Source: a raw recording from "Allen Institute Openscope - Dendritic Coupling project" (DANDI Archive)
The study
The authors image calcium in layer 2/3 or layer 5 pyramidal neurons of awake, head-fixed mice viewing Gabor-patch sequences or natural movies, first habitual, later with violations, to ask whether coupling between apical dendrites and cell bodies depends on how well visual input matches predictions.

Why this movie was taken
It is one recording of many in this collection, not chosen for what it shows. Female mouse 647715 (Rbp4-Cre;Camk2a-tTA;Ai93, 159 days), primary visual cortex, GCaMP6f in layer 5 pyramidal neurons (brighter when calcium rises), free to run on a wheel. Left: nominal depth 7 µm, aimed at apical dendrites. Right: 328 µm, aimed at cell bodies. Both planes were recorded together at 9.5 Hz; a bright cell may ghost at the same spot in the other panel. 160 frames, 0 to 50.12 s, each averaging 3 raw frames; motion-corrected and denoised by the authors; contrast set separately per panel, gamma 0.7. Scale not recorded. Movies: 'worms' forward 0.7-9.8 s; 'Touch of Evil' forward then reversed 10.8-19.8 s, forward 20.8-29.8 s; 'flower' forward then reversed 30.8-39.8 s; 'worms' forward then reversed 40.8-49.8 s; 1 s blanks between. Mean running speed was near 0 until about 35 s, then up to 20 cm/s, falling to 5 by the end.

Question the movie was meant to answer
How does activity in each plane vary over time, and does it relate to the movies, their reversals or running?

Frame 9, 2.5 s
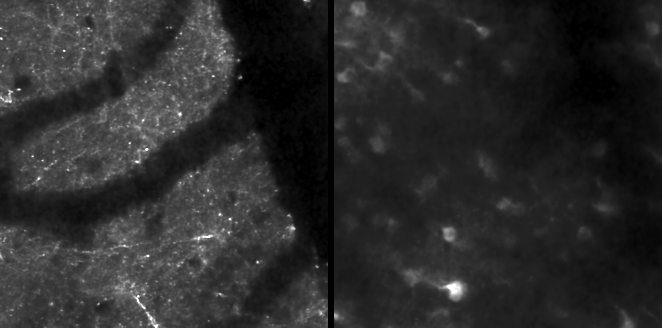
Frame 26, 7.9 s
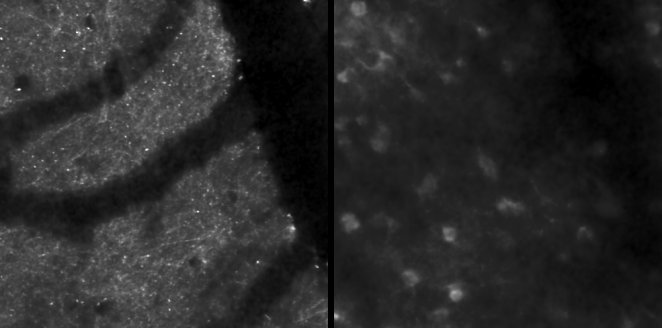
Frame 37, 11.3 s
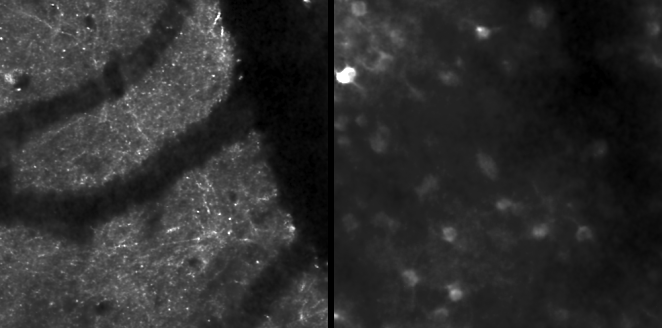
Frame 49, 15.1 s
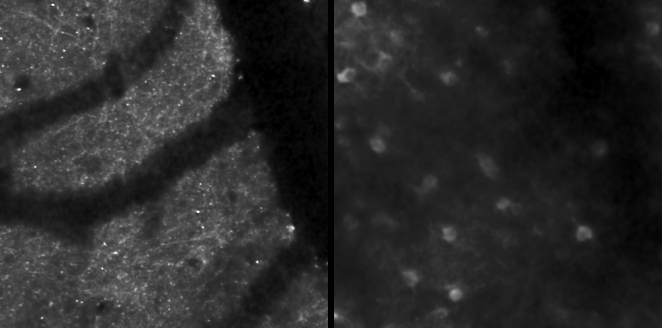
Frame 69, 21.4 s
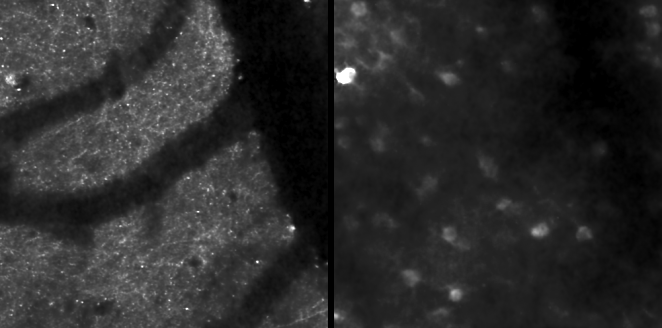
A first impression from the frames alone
Three soma-tuft pairings recur in the same order in both 'worms' showings. Seen: the far-edge pairing appears at 1.6 and 41.6 s (0.9 and 0.8 s after onset). The lower-cell pairing follows at 2.2-2.5 and 41.9 s. The beaded-spot pairing comes at 5.0-5.4 and 45.1 s (about 4.3-4.7 s after onset both times). The notes treat these separately; together they form an ordered sequence that returns 40 s later despite the change from stillness to running. Image-locked recruitment of soma and tuft together is a plausible reading. Against it, other cells active in the first showing did not clearly repeat, the lower pair's latency shifted, and the beaded spots also lit at 33.7 and 39.1 s.

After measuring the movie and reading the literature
Same cells refire when a movie clip returns
When a mouse saw the start of the same film clip again 40 seconds later, the three chosen cell bodies and three dendrite spots lit up again in the same order, but most other active cells did not repeat, and only one of the three proposed cell-and-dendrite pairs behaves like a true pair.

The test that matters most could not be run: this excerpt holds 480 of 37,455 raw frames and two 'worms' showings, so reliability over many presentations is unknown, and gaze was not available.

Within that limit the sighting is real. Layer 5 cell bodies and layer 1 dendrites were imaged together. All 6 named structures fire near the start of both showings in the same order, using masks drawn only on the first. Motion and repeated frames do not explain it.

Beyond the chosen cells the effect is modest. Among all active sites, 4 of 9 dendrite-plane and 3 of 10 soma-plane onsets recur (p=0.011, 0.015), and the three soma-plane hits are the named cells. Over 9 s the soma plane is not significant (3 of 15, p=0.10). The dendrite plane matches the second showing better than any other moment (rank 1 of 120); the soma plane ranks 6 of 120. A second mouse supports clip-locking: all 3 'worms' pairs recur in its soma plane, its 6 mismatched pairs do not. Touch of Evil gives mixed results, and other recordings mostly none.

Two points narrow the finding. Timing: the far-edge pair is fixed, but five structures around the lower soma come 0.6-0.7 s earlier in the second showing, about two frames. Running was a natural suspect, but across seven clip comparisons in the soma plane early and late shifts do not follow speed consistently. The same three somata also fire in that order after 'flower' onset, so clip onset is a live rival for the early cells.

Pairing: one of three stands. The distant soma and beads correlate at 0.78 outside both showings, with no better partner among 236 dendrite-plane or 378 soma-plane sites, and share 6 of 8 soma peaks. The lower pair (r=0.07) and far-edge pair (r=-0.06) are no better than time-shifted data; they meet mainly at clip starts. Published work finds nearly all layer 5 tuft events in the soma too, so the low branch, firing alone at 29 s, probably belongs to another cell.

Processing: three-frame averaging and the authors' denoising can blur timing by a few tenths of a second, and plane-to-plane ghosts occur at the somata's own positions. Neither would create matching events 40 s apart at separate places. The short excerpt can make an occasional match look reliable.

The ordinary account is best: sparse, clip-locked responses, known for layer 2/3 in V1, here in layer 5 somata and layer 1 dendrites. Cause and dendritic mechanism are untested.

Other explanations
1. Clip-onset or luminance response rather than content (20% overall; higher for S1/B1). For: the same order follows 'flower' onset. Against: mismatched clips do not match as populations, and S3 recurs 4 s in.
2. Running sets the 0.6 s advance (15%). Tested in a check, mixed. For: still-to-running pairs come early (main -0.6 s in both planes; rec_15985721 Touch of Evil start -1.18 s, soma); fast-to-slow worms 1/3 comes late (+0.41). Against: fast-to-slow worms 1/2 comes early (-0.39), worms 2/3 shifts +0.66 with no speed change, and Touch of Evil second half shifts 0.00 despite 9 to 25 cm/s. Not consistent.
3. Eye movement or arousal triggering the S2 group (15%): untested, no gaze data.
4. Chance plus selection of the three pairs (7%): three items match order 1 time in 6, and in the soma plane the effect rests on these cells. Against: dendrite rank 1 of 120 and the second mouse.
5. Crosstalk (5% for named branches): ghosts are present at the somata's own positions (r 0.68-0.80), but the branches lie elsewhere and have other shapes.
6. Motion or focus (<3%).
7. True coupling in all three pairs (5%); S3/B3 alone 65%.

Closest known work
Nearest opened: PMC8397750 (passages read). V1 layer 2/3 neurons answer repeated natural movies with sparse episodes, stable in time, variable in gain. Same: sparse cells refire at clip moments. Left as new: only the place (layer 5 somata and layer 1 dendrites together), on two showings.
PMC6974354 (passages read): V1 layer 5 soma-tuft coupling is strong and asymmetric, unaffected by gratings or locomotion; almost all tuft events also appear in the soma. S3/B3 fits; B2 firing without S2 suggests different cells. It traced single cells and used gratings and darkness.
PMC10860604 (passages read): Gabor and visual-flow responses in separate soma and dendrite recordings.
PMC10619982 (abstract only): movie-fields in visual areas and hippocampus; no dendrites.

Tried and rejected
- Frame-normalised correlation: dominated by quiet frames and gave weaker ranks (dendrites 12 of 118, somata 3 of 118); replaced by energy-weighted block similarity.
- Unmerged seeds: a mismatched pair came out positive (Touch of Evil/flower, 35 of 41, p=0.001) because one cell supplied many seeds; merged in a check.
- Second half of 'worms': weak (dendrites rank 4 of 109, somata 10 of 109); unmerged sites 0 of 4 and 0 of 5. The reversal moment is not recorded. No clear mirrored replay.
- Wider lag search: somata rank 4 of 119, dendrites 1 of 119.
- Running as cause of the advance: inconsistent.
- rec_15985721 dendrites: ranks 4-6 of about 65 for 'worms'; Touch of Evil 3 of 18, p=0.38.
- rec_15984496 (Gabors) was opened but has no film clips.

